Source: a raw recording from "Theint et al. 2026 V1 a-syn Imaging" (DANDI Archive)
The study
Lewy body dementias involve alpha-synuclein aggregates in cortical neurons and impaired visual perception. Thy1-jRGECO1a mice were injected in primary visual cortex (V1) with alpha-synuclein pre-formed fibrils, which seed aggregates, or a control solution, then imaged awake through a cranial window over the following months.

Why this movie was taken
It is one of many recordings collected to compare spontaneous and visually evoked activity. Mouse 828, awake and head-fixed, faces a black screen 3 months after injection; the file does not say which injection it got. Two-photon imaging of upper-layer V1. jRGECO1a, a red calcium indicator, brightens in neurons and their processes when they fire; it does not report aggregates. Left: fluorescence, fixed contrast. Right: same field, dF/F against each pixel's 30th percentile in this clip, smoothed, 0% black to +94% white; faint flickering grain is photon noise. Pixels 1.1 µm, each panel about 410 µm wide. The clip is a 60 s excerpt of a 300 s recording at 10 Hz, 4 raw frames averaged (0.4 s per frame), so brief events are blurred. Frames are rigidly aligned; motion in depth and bleaching are uncorrected. No stimulus events are listed.

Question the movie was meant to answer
Which neurons are spontaneously active without a visual stimulus, how often, and are their events isolated or shared?

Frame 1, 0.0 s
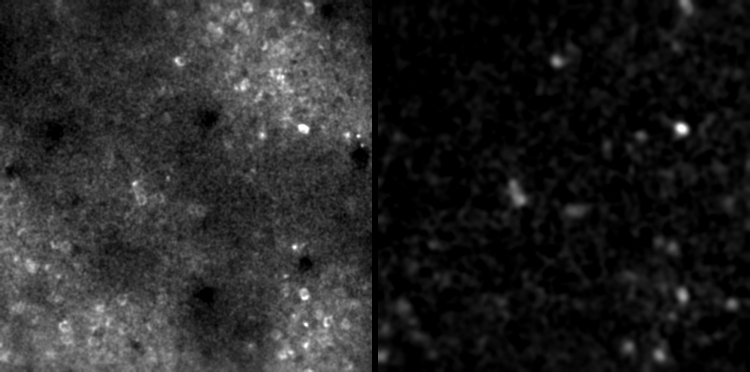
These are excitatory, mostly pyramidal neurons in the upper layers of mouse V1, where the Thy1 promoter typically drives expression. Many somata appear as rings because jRGECO1a fills the cytoplasm and largely spares the nucleus; the haze between them is probably neuropil, the mesh of dendrites and axons. The round dark gaps are probably blood vessels passing through the plane, and the broad dim zones may lie beneath surface vessels, so dimness there need not mean silence.

When a neuron spikes, voltage-gated channels admit calcium, the indicator binds it and brightens, then fades as calcium is cleared. In V1 of Thy1-jRGECO1a lines the signal halves within about 110–180 ms after a visual response (PMC6181368), so here a short burst can come and go within one 0.4 s frame, and a cell that stays bright for longer has probably kept spiking. With only a black screen, firing should come mainly from recurrent cortical input, thalamic drive and behavioural state. Fibril-seeded alpha-synuclein could alter this balance, but this mouse's injection is unknown.

At the start, activity is sparse. One compact soma at the edge of the densely labelled patch is strongly above its own baseline, a few scattered cells are moderately raised, and an elongated pair of spots could be two neighbours or a soma with its process. Most visible somata stay near baseline, and the neuropil shows no broad rise. These transients may have begun before the clip, so their simultaneous presence does not yet show shared firing.

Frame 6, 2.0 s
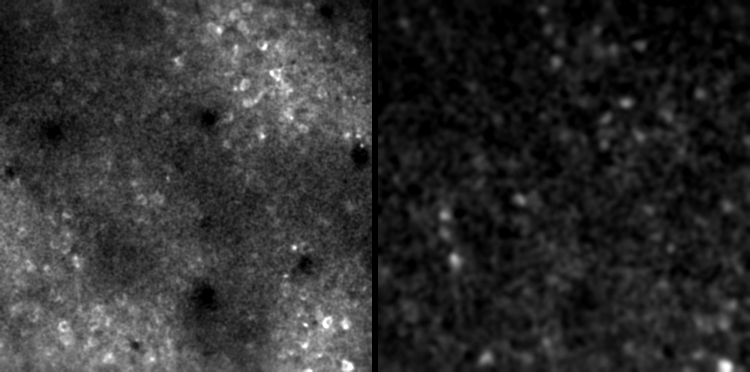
Activity passes from one small set of neurons to another rather than the starting group firing on together. The soma at the edge of the dense patch stays high for about 0.8 s, then fades almost to invisibility by 2.0 s, as expected when spiking slows or stops and calcium is cleared. A cell on the opposite side of the field lights up at 0.4 s and drops abruptly after 1.2 s. In the elongated pair, the upper spot fades while the ring-shaped soma climbs to a peak near 1.2 s and a ring beside it rises too. These separate time courses favour several sources over one soma with its process, and the two rings may share input.

At 2.0 s the haze rises weakly across much of the field as other somata brighten, including one in a far corner. This could be shared neuropil input, perhaps from an arousal change, but a depth shift is an equal contender: several rings appear or vanish together and a vessel gap looks broader.

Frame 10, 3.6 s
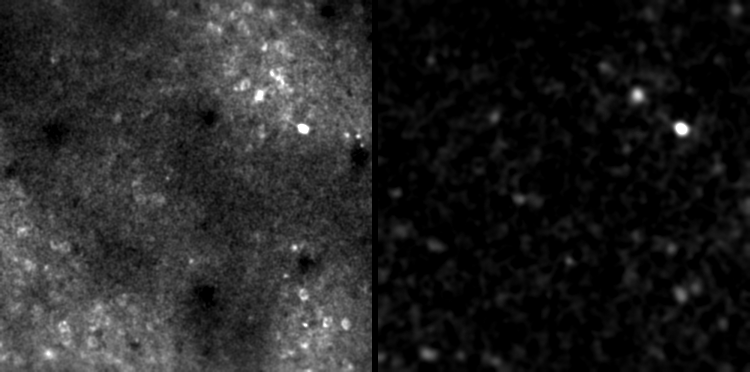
Activity moves on again, from a brief multi-cell episode to strong firing in one neuron. At 2.8 s several somata near the lower vessels brighten together, including a close pair and two cells further off, while the neuropil is about 10% above baseline across the field. By 3.2 s most are near baseline. The brightest of the group was already building at 2.4 s and lingers at 3.2 s, so it probably spiked for longer. The others appear and vanish within about one frame, which this fast indicator allows for a short burst (PMC6181368). Together with the raised neuropil this fits brief shared input, although some depth motion cannot be excluded.

The starting soma at the edge of the dense patch is better evidence of isolated spiking. It jumps from near baseline to very bright between 2.8 and 3.2 s and stays high at 3.6 s, suggesting a second burst after a quiet gap. A neighbour in the patch climbs more slowly over the same frames, perhaps through common input. The haze meanwhile falls, so the two cells are not riding on a field-wide rise. The adjacent rings fluctuate together, which fits common drive or common motion.

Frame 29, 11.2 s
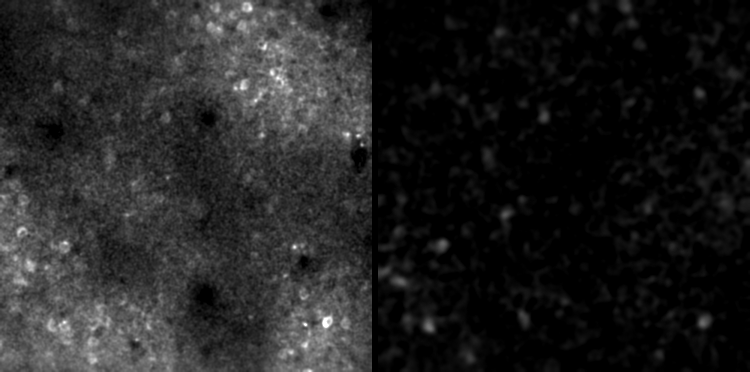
The dense-patch burst ends and activity becomes dispersed, with some neurons returning repeatedly. The edge soma and its neighbour are both near baseline by 4.8 s, as spiking stops and calcium is cleared. At 5.2 s a soma below the dim zone fires for about one frame. At 6.0 s a cell at the margin opposite the dense patch rises strongly, then sinks slowly and is still at about half its peak at 7.2 s, far slower than the indicator clears, so it probably kept spiking at a falling rate.

More informative is a trio, two neighbouring somata in the dim zone and one below the lower vessels, about 160 µm from the upper of them. All three are raised at 4.8 s, weak at 6.0 s, and raised again at 10.0 s, when the upper neighbour is strongest; at 8.8 s the lower neighbour and the distant cell lead. This repetition hints at a loosely coupled group with shared input, but a plane returning to the same depth would also reveal the same cells. Another dim-zone neuron, on the far side of a vessel, starts up from 8.8 s and peaks at 9.6 s, as does a soma at the outer edge of the dense patch.

By 11.2 s most are quiet. A few rings near the opposite margin brighten moderately while the fine tissue texture looks unchanged, so this is probably weak firing. One soma near the lower vessels looks very bright but is only moderately above its own high baseline.

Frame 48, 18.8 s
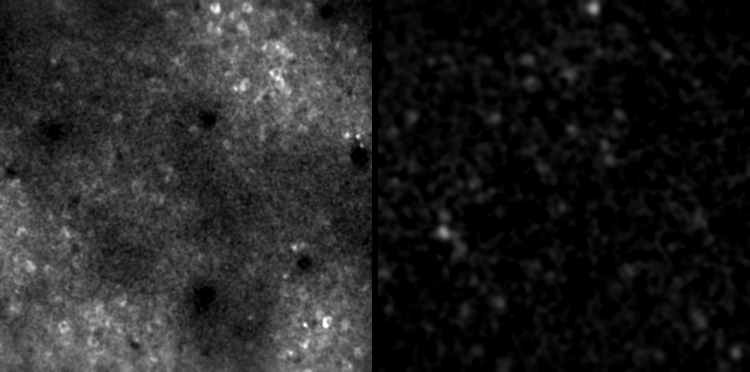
Firing grows stronger and more distributed, then subsides, and one neuron fires again and again while others change around it. A soma in the dim zone is well above baseline at 12.4 s, peaks again at 13.6 s and most strongly at 14.8 s, is near baseline at 16.4 s, and returns almost as strongly at 17.2 s. It drops close to baseline between the peaks, so this is a train of separate bursts rather than one sustained event.

At 12.4 s a soma in the patch below the lower vessels brightens with the local haze, perhaps through shared regional input. At 13.6 s several separated cells are raised, strongest near the margin opposite the dense patch, and most have faded by 15.2 s. Their timing overlaps, but that alone does not establish coupling.

At 16.4 s two neighbouring somata below the lower vessels rise together. One is near baseline by 17.6 s; the other dips at 16.8 s and recovers by 17.6 s, so they probably share a start but not the firing that follows. A soma at the outer edge of the dense patch then becomes the strongest cell at 18.0 s and is weakening by 18.8 s, when a cell near the opposite margin is briefly raised.

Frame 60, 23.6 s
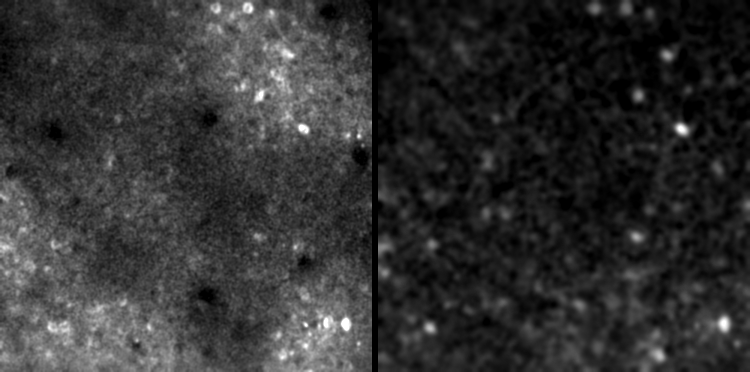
Firing passes through single cells, falls to a field-wide low, then returns in many neurons at once. The soma at the outer edge of the dense patch dips at 19.2 s, peaks strongly again at 19.6 s and is near baseline by 20.4 s. The dim-zone neuron that burst repeatedly earlier is raised again at 20.4 s and fades by 21.2 s. These staggered events look isolated, and both come from cells that had already fired.

At 22.8 s almost the whole field, neuropil included, drops about 7% below baseline. The fine tissue texture does not change, so a depth shift is unlikely, and compact spots that barely respond to activity mostly dim much less, so dimmer illumination is unlikely too. A brief lull in shared cortical input is the better reading; in other V1 recordings neuropil activity is coherent over at least 200 µm (PMC5519560).

By 23.2–23.6 s the haze rebounds to about 10% above baseline and separated somata rise together, strongest in the starting soma of the dense patch's edge and in one neighbour of the pair below the lower vessels. Common drive, perhaps arousal, would fit. A narrowed vessel gap and altered texture suggest the plane also moved a little, so the two very bright somata are better evidence of spiking than the weaker ones.

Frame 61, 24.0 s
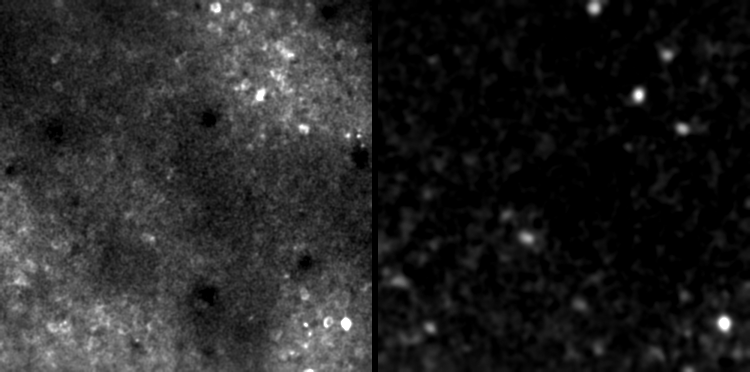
The shared rise collapses within one frame, leaving a few neurons that keep or increase their firing. The neuropil falls back to about baseline and the weaker somata fade with it, including one in the dim zone above a lower vessel. jRGECO1a in these mice clears fast enough for this (PMC6181368), so a brief shared input that has simply ended explains it, although the plane may also have settled.

Against this falling background, one soma inside the dense patch climbs from moderate to strong and the very bright neighbour of the lower pair stays high, so both probably kept spiking. The starting soma at the patch's edge drops well below its peak but remains raised, consistent with calcium being cleared after a short burst. Of two nearby rings at the far margin of the patch, one brightens while the other dims, which argues against simple common drive there. Another soma newly rises in the dim zone, so recruitment is staggered even within this episode.

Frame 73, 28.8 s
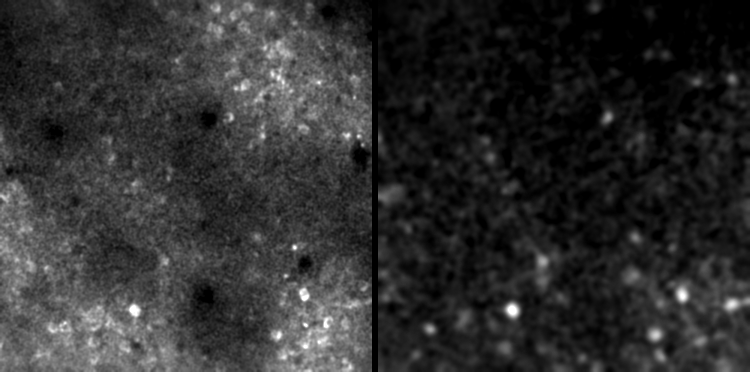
The shared episode breaks up into staggered events, with several neurons returning, and firing then shifts from the dense patch to the opposite half of the field. The bright neighbour of the lower pair is near baseline by 24.8 s. A cell in the lower patch opposite, raised since 23.6 s, peaks at 25.6 s and stays moderately raised for more than a second, so it probably keeps spiking. The strong soma inside the dense patch fades by 25.6 s and climbs again at 26.4 s, probably a second burst. By 28.0 s activity within the patch has moved to a cell group nearer its centre and, moderately, to the starting soma at its edge.

At 28.8 s a soma below the dim zone, unseen since a brief event at 5.2 s, becomes very bright, while one beneath a lower vessel, moderately raised at 24.8 s, returns more strongly. The surrounding neuropil rises about 20% as the patch stays at baseline. Regional input could drive this; the tissue texture also departs from its usual state, so a tilt or small depth shift may contribute. A bright spot with a thin extension at the field margin is probably a dendrite; whether it carries a calcium signal or has merely entered the plane is unclear.

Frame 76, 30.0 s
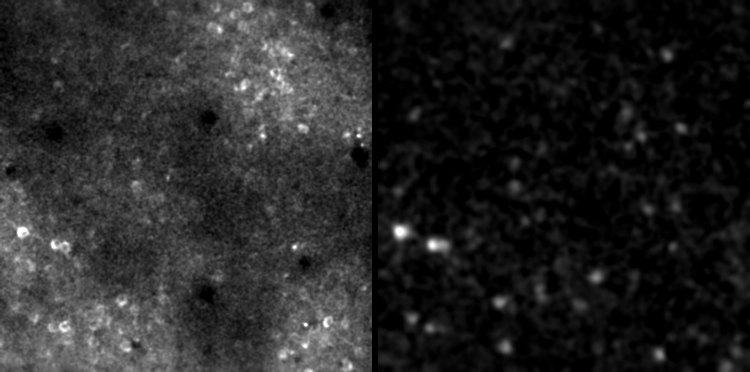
Firing moves again, from the short-lived group below the dim zone to three neurons on the side of the field opposite the dense patch. The very bright soma below the dim zone is almost undiminished at 29.2 s, about half as bright at 29.6 s and near baseline at 30.0 s, so it probably kept spiking briefly and then stopped. The soma beneath the lower vessel loses most of its signal in a single frame, and the thin dendrite-like process fades over two. Both rates are within reach of jRGECO1a clearance in these mice (PMC6181368), so their fading does not by itself show that the plane passed through them.

At 29.6 s the neuropil is again up across the field and two touching rings become moderately raised, along with a soma at the dense patch's border that soon fades. By 30.0 s one of the rings is strong and the other holds, and a soma nearer the margin jumps from near baseline to very bright while the haze falls. Local spiking fits best, perhaps from shared input.

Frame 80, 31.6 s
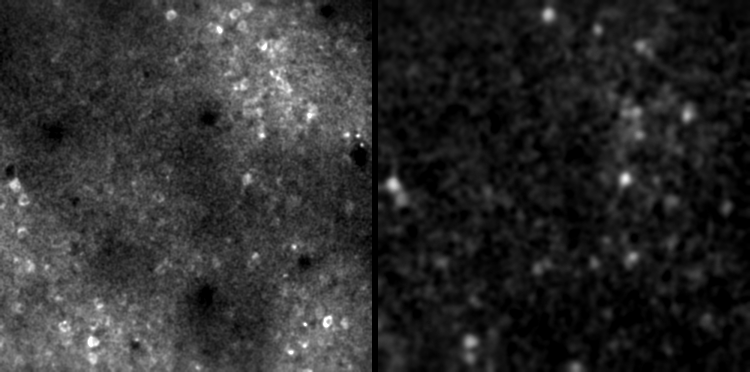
The trio's firing ends, one neuron fires almost alone, and activity then spreads to separated cells. The soma nearer the margin fades stepwise, bright at 30.4 s and weak by 30.8 s. The touching rings lose most of their signal by 30.4 s, which ordinary clearance can do once spiking stops.

At 30.8 s a soma at the outer edge of the dense patch peaks while the neuropil sits close to baseline. It is not the starting cell, which lies more than 100 µm away and stays quiet. It is still moderately raised over the next three frames, longer than clearance alone needs, so it probably goes on spiking at a lower rate.

The haze then rebounds to about 8% above baseline. A soma in the patch below the lower vessels, already raised at 30.4 s, peaks at 31.2 s and remains up. By 31.6 s adjacent somata at the margin opposite the dense patch, one in the dim zone and another outside the patch have brightened. Shared input is plausible. Over these frames the overall pattern of visible somata also moves away from the one seen so far, through a change in which cells fire, a small drift of the plane, or both.

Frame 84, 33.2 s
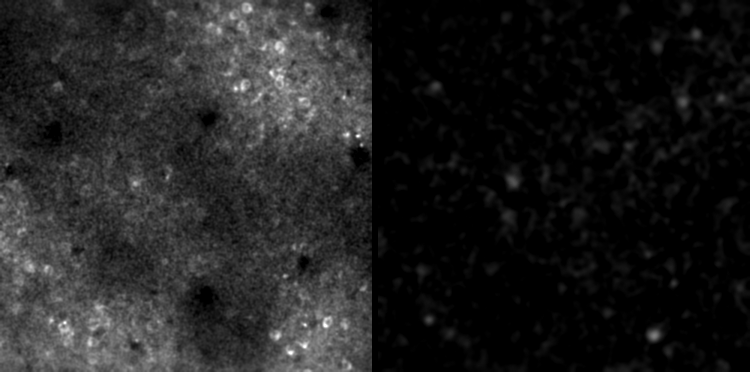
The spread of activity at 31.6 s breaks down into staggered single-cell events, then the shared neuropil signal drains away. The bright soma in the dim zone below the dense patch weakens at 32.0 s and is nearly lost by 32.4 s. The upper soma at the margin opposite the patch stays up longer and disappears by 32.8 s, so the two probably stopped spiking separately. In the patch below the lower vessels, one of two adjacent somata drops at 32.0 s while the other peaks, yet both are moderately raised at 32.4 s. Separate firing explains that alternation most simply.

At 32.8 s a soma at the dense patch's border becomes strong, with others toward the far corner and in the dim zone; all weaken by 33.2 s. The neuropil, about 8% up at 31.6 s, is back at baseline by then, while the fine texture of the tissue holds. That favours a fading shared input over a sudden depth shift. One soma beneath a lower vessel newly rises against this fall, probably by spiking.

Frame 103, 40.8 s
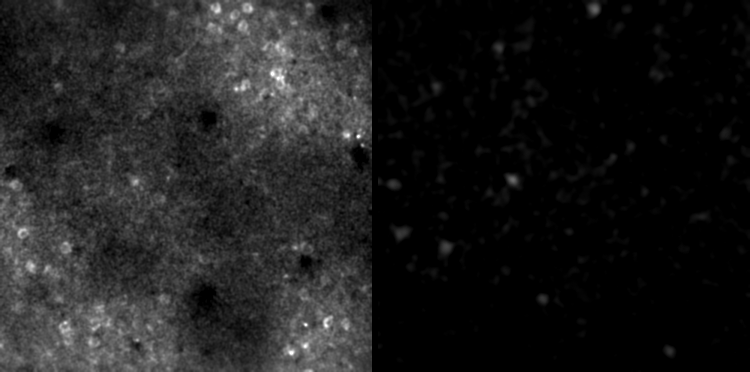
The low is broken by two strong single-cell bursts, firing then hands over within a local cluster, and a shared rise gives way to another field-wide low. At 33.6 s a soma on the dense patch's edge beside the corner vessel becomes very bright and is nearly gone a frame later. At 34.0 s the starting soma bursts while the neuropil falls about 2.5% below baseline, so both are good evidence of isolated firing.

By 34.4 s several separated somata are raised, including one beside a lower vessel, but the strongest lies at the field margin opposite the dense patch. It is nearly back to baseline at 35.2 s and bright again at 35.6 s, so it probably fired two bursts. By 36.8 s it has faded and two neighbours within about 25 µm are bright instead. That succession fits local or shared input with staggered spiking.

At 38.0–38.4 s the neuropil is diffusely raised and one soma in the patch below becomes extremely bright, a strong candidate for a burst, returning to baseline by 39.2 s. The neuropil then collapses everywhere and the low persists at 40.8 s. The tissue texture looks ordinary during it, which favours a lull in shared input over a change of depth.

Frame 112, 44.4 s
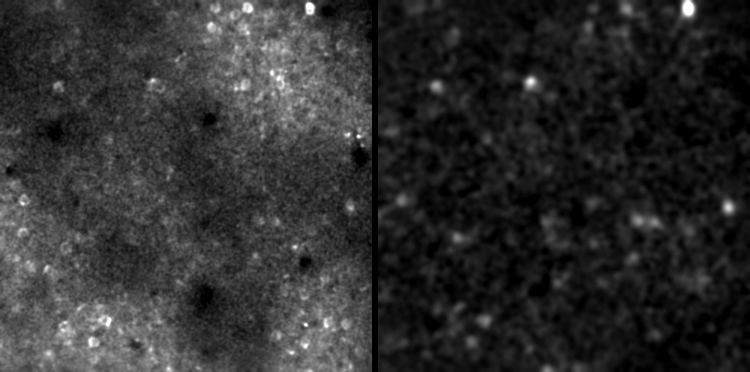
The field-wide low lifts, and one neuron fires strongly before activity spreads to several separated cells. The soma on the dense patch's edge beside the corner vessel brightens by 41.6 s and is very strong at 42.0 and 42.4 s, while much of the neuropil stays low, so this is a local burst. It is near baseline at 43.2 s and very bright again at 44.0 and 44.4 s. A distant soma on the opposite side follows a similar, weaker course, raised at 42.0 s, absent at 43.2 s and back at 44.0 s. The neuropil is up and the tissue texture unchanged when both are dark at 43.2 s, so a passing depth shift is unlikely; two bursts, perhaps with shared input, fit better.

In the gap, a soma below the lower vessels rises at 42.8 s, and another at the patch's border is briefly raised. By 44.4 s the haze is up about 9%, a soma between patch and dim zone has climbed from weak to strong, and a close pair above a lower vessel has brightened over two frames. This stepwise build-up favours recruitment by common drive. A soma at the field margin appears abruptly, probably a burst, though its entry into the plane remains possible.

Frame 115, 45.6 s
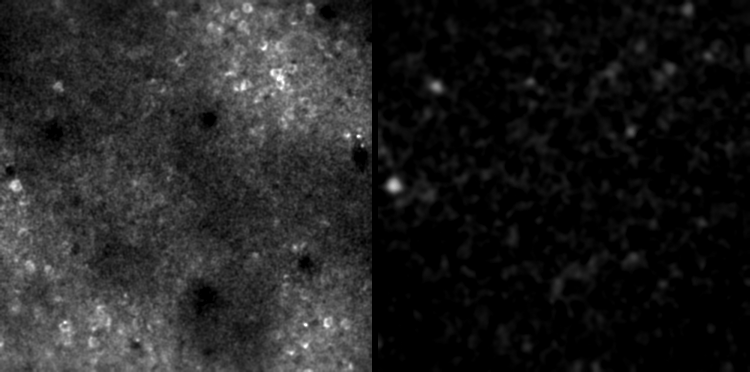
The shared episode ends in staggered fashion, and firing passes to two neurons on the side opposite the dense patch before the neuropil falls back. By 44.8 s the close pair above the lower vessel is lost and the soma between patch and dim zone is at half its peak, as this fast indicator allows once spiking stops. The edge soma beside the corner vessel halves at 44.8 s and again at 45.2 s. The soma at the far margin declines more slowly, so it probably kept spiking for another frame.

A distant soma, moderate at 44.4 s and weak at 44.8 s, becomes very bright at 45.2 s and then subsides. The neuropil is still raised at that moment, by about 7%, so this burst rises far above a shared signal rather than against a silent field. At the margin opposite the patch a moderately raised ring disappears by 45.6 s and a neighbour about 20 µm away is strong instead. That looks like local handover. By 45.6 s the neuropil is back near baseline, and the tissue texture gives no sign of a shift in depth.

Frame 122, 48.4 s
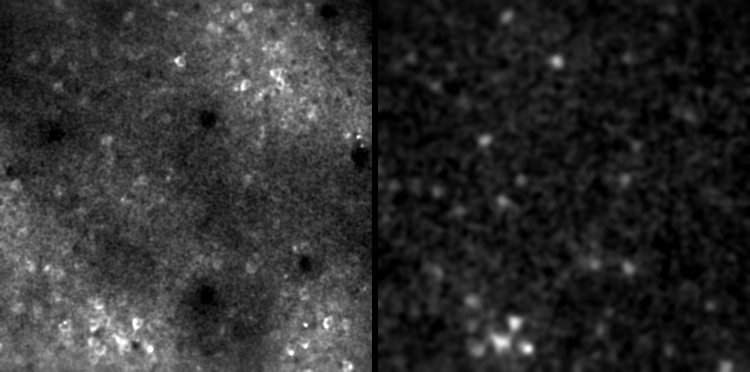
Firing passes through a few separate neurons, pauses, then gathers in a local group. The strong soma at the margin opposite the dense patch peaks at 46.0 s and is weak at 46.4 s, while the distant soma from the 45.2 s burst becomes very bright again, probably a second burst. A compact spot above a lower vessel, a small soma or a process, builds over the same two frames. The edge soma beside the corner vessel fires again at 46.8 s. All have largely faded by 47.2 s.

At 47.6 s a soma inside the dense patch and one in the patch below the lower vessels jump together. By 48.0 s the first is only moderately raised and the second weak, so common drive is possible, but a single coincidence proves little.

By 48.4 s several somata beside a small vessel in that lower patch are raised, three strongly and within about 30 µm of one another, as the surrounding neuropil rises. The tissue texture does not change, so shared local input fits better than refocusing, and the weaker simultaneous rises elsewhere could reflect broader drive.

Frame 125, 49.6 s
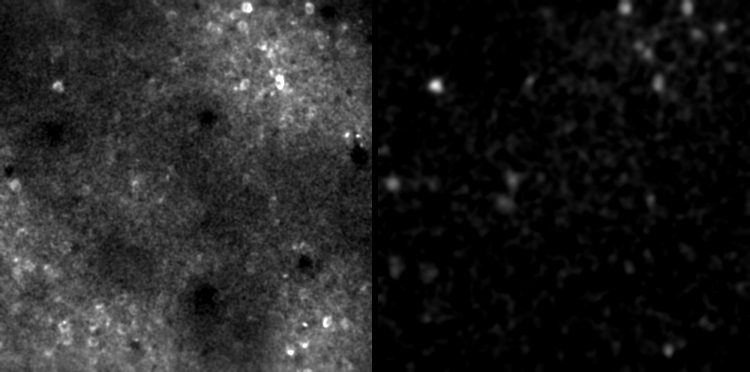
The local group breaks up at once, and firing passes through single cells to the dense patch and a neuron on the opposite side. Of the three strongest somata beside the small vessel, only one is still bright at 48.8 s, and it is weak by 49.2 s. The others fall to half or less within one frame, which jRGECO1a in these mice can do (PMC6181368). A single short volley, prolonged in one cell, would explain the pattern.

At 48.8 s one soma in the dim zone becomes very bright and another at the patch border rises; both are weak or gone a frame later. By 49.2 s a soma at the patch's outer edge peaks, then declines as calcium clearance predicts, while a distant soma climbs over two frames to become the strongest.

By 49.6 s the neuropil falls to about baseline over much of the field but less within the dense patch, where the edge soma beside the corner vessel rises. Regional input could explain that difference; the distant soma's build-up against falling haze is better evidence of local spiking.

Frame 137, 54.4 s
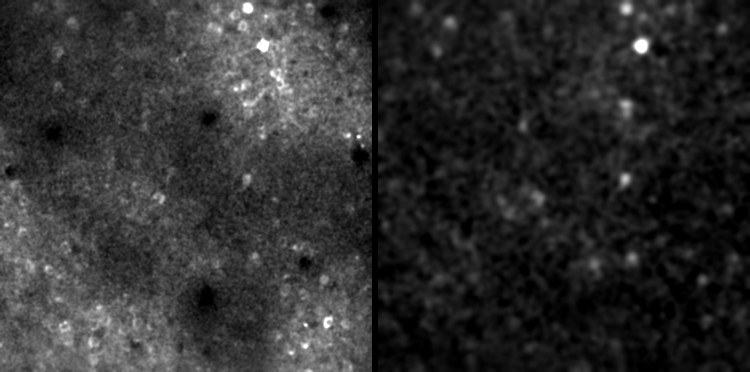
Firing passes through strong, mostly single-cell events, then ends in a broader rise around one very active neuron. The edge soma beside the corner vessel bursts hardest at 50.0 s and is fading by 50.4 s, when a soma at the margin opposite the dense patch is very bright. The distant soma declines meanwhile. By 51.2 s only weak, scattered activity is left.

From 51.6 s a soma in the patch below the lower vessels is extremely bright. It drops by nearly half at 52.4 s, is bright again at 52.8 s although the neuropil has fallen, and is only weakly raised at 53.6 s. This is good evidence of two local bursts, each followed by calcium clearance.

The corner-vessel soma is strong again at 53.6 s but gone by 54.4 s. By then another soma inside the dense patch is extremely bright, after a moderate rise at 54.0 s, and the haze and a few dim-zone somata rise with it. Shared input could drive that wider rise. A curved, dendrite-like process also becomes distinct in the patch; calcium entering the dendrite or a slight change of focus could each show it.

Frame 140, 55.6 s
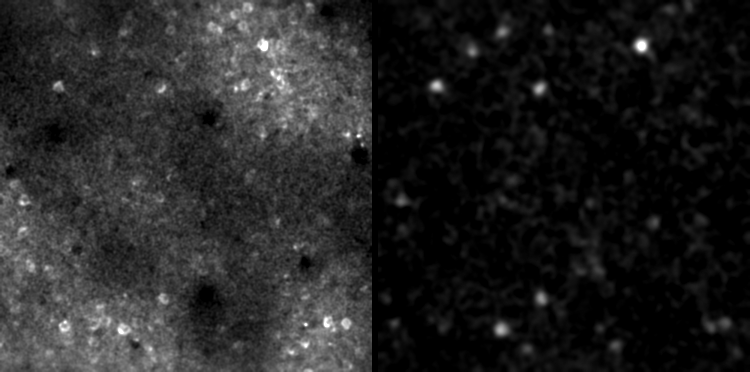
The wider rise recruits more neurons before it ends, and one neuron keeps firing through it. At 54.8 s the neuropil is about 10% up and more cells are active together than in any other frame of the clip: a distant soma flares on the opposite side, two somata and a spot in the lower field jump, and the corner-vessel soma is raised again. The tissue texture is stable, so common drive is the best reading.

The soma inside the dense patch dips only slightly at 54.8 s and is very bright at 55.2 and 55.6 s as the neuropil sinks back toward baseline, so it probably spikes repeatedly. The distant soma dims at 55.2 s and begins to return at 55.6 s. Its dip comes one frame after the patch soma's, which argues against the two simply firing together.

One soma below the lower vessels stays up for two frames and then falls. At the margin opposite the patch another becomes very bright at 55.2 s but is weak a frame later, as expected of a short burst. By 55.6 s another soma outside the patch and two in the lower field have brightened against the falling haze, which fits separate local firing better than a field-wide drive.

